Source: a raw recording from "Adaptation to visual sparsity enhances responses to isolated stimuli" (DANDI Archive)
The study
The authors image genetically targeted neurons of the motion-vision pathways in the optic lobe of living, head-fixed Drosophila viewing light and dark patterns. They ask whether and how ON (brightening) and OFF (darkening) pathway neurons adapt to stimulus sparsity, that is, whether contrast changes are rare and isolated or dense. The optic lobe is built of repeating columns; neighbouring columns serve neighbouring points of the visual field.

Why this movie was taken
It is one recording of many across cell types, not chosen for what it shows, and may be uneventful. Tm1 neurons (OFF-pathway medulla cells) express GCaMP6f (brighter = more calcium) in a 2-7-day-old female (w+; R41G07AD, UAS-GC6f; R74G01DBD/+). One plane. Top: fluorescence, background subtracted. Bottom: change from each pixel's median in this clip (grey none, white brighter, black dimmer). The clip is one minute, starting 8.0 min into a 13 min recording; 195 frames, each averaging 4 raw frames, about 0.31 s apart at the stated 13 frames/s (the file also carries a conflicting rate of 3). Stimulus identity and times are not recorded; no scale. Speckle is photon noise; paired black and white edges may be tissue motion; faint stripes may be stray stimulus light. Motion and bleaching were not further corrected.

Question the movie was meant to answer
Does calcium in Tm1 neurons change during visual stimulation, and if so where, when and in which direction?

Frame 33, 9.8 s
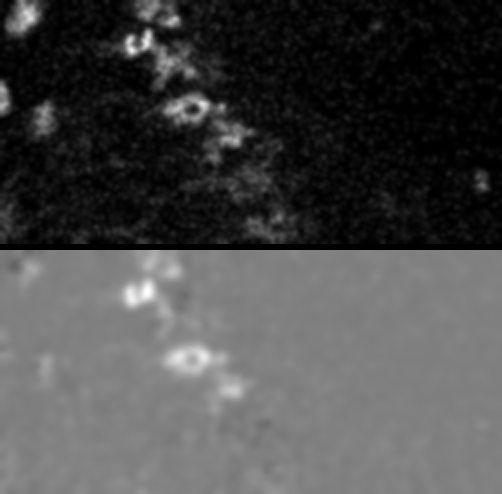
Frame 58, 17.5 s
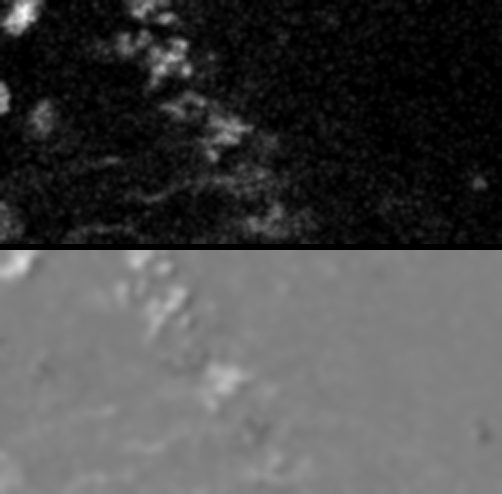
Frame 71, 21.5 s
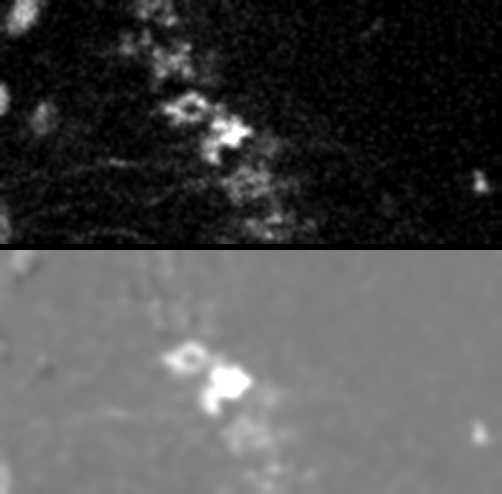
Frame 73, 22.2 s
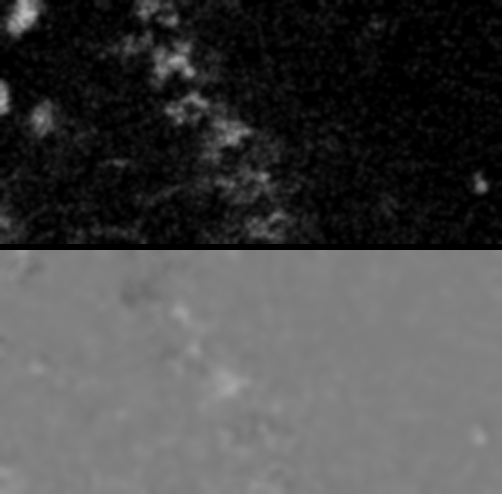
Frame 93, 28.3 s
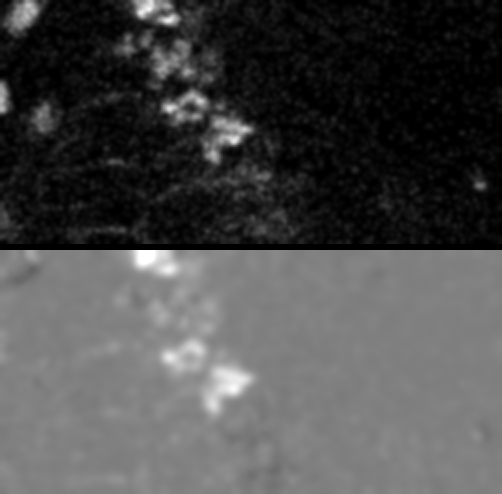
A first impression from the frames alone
Two distant sites repeatedly flash together: possibly two layers of one Tm1 neuron. Seen: the isolated profile and the faint patch brighten together at 9.2, 21.5, 25.8, 38.5, 46.5, 51.1 and 54.5 s, often while the bright columns stay low, and the isolated profile stays near median at 28.3 s when the fourth and fifth are strong. Known: Tm1 has arbors in more than one medulla layer and a lobula terminal. Inference: the pair may be proximal and distal compartments of one partly in-plane cell. That would allow direct comparison of input-side and output-side calcium within a cell in this existing recording. Shared visual drive to two different cells remains possible.

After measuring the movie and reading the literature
Two distant spots brighten together in one fly
In one minute of recording from one fly, a faint patch in a row of Tm1 nerve branches and a small spot far from it brightened together in six of the spot's seven strongest events, most likely because both belong to one nerve cell, although no connecting fibre could be traced.

Tm1 neurons carry OFF signals from the medulla to the lobula. Here a row of arbors fills the field's centre, fibres leave it, and one compact profile lies alone beyond. The deciding tests for a one-cell claim (z-stack, sparse labelling, known stimulus) cannot be run on this clip, and the test that could be run, tracing a correlated fibre between the sites, failed.

The synchrony is real. Detrended r is 0.76 against a circular-shift maximum of 0.28, the highest of 90 ROI pairs more than 100 px apart. It survives removal of seven arbors (0.72), motion (0.81) and the largest event (0.75). Of seven large profile events, six are shared; of six large patch events, all are. With a lower threshold it is 9 of 12 and 8 of 10. Frame 85 is nearly profile-only and frame 193 patch-only, and one time shift also gave 6 of 7, so the correlation, not the event count, carries the claim. The pair stays silent in two of four strong fourth-arbor events, not all. The patch lies beside the fourth and fifth arbors; the region between fifth and sixth is mostly a different signal.

One cell seen twice is the best reading, at about 72%. After noise correction the pair correlates at 0.92 (0.79-1.00), compatible with one signal, though the quiet-period value is 0.71. Electron microscopy shows one Tm1 per column linking corresponding medulla and lobula columns (PMC6797552), so I favour arbor plus lobula terminal or axon. A second fly offers related but not identical support: an isolated profile and a fibre pointing at it share 9 of 9 large events, but its arbor is not in view and the last gap is weak (0.30-0.43). Two cells seeing the same point remains at about 20%.

Could the processing have made it? Averaging four raw frames can merge events less than 0.31 s apart (longer if the file's conflicting rate of 3 is true), so delay and order are unmeasured; the 2.2 px smoothing and fixed contrast cannot link sites 210 px apart. A single plane hides any link above or below. The excerpt is one minute of thirteen, and I tested only this minute. Background subtraction is common to all pixels, yet other arbors do not follow.

What is new is small: one candidate Tm1 whose two sites are active together, in line with published anatomy. The dataset record does not mention it; the paper was unavailable.

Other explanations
(a) Two different Tm1 cells with the same or overlapping visual drive: about 20%. For: one-sided frames 85 and 193, quiet r 0.71, stimulus unknown. Against: one Tm1 per column, and no other distant pair matches as well.
(b) Another labelled cell type with the same drive: about 5%; untestable here.
(c) Motion, light bleed, whole-field flash or processing: about 3%. Against: motion r between -0.10 and 0.10; 0.81 after motion regression; sites about 210 px apart; other arbors do not follow.
(d) A second medulla layer rather than lobula or axon is a minority sub-case of the same-cell reading; layer cannot be told.

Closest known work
Nearest: PMC6797552 (opened, passages), electron-microscopy tracing of Tm1, Tm2 and Tm9 from medulla to corresponding lobula columns. Same: one cell, two distant sites. Differs: no activity. Left as new: only that one candidate pair is active together in a live recording.
PMC8371135 (opened, passages): GCaMP6f in Tm1 axon terminals responding to OFF bars. Same cell and sensor; in the passages read, terminals only.
PMC6338461 (opened, passages): Tm1 terminals small, columnar, within Lo1. Fits a compact profile; anatomy only.

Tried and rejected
Fibre between the sites: not found. A bridge signal of 0.28 fell to 0.06 with a tighter box. Lower fifth/sixth patch as partner: rests on 38.5 s. Other small profiles ('grey', top right): best far match 0.29 and 0.32. Top-left cell body: 0.33 raw is slow drift, 0.07 detrended. Left and right parts of the profile agree at only 0.20 unsmoothed, from sideways jitter (L and R correlate oppositely with its position); summing removes it. Mi1, Tm3 and rec_16123870 as controls: too synchronous or dense. Not run: raw 13 frames/s over 13 minutes, delay, z-stack, sparse label. The first version of this report said there was no clear zero-lag failure; frames 85 and 193 contradict that.

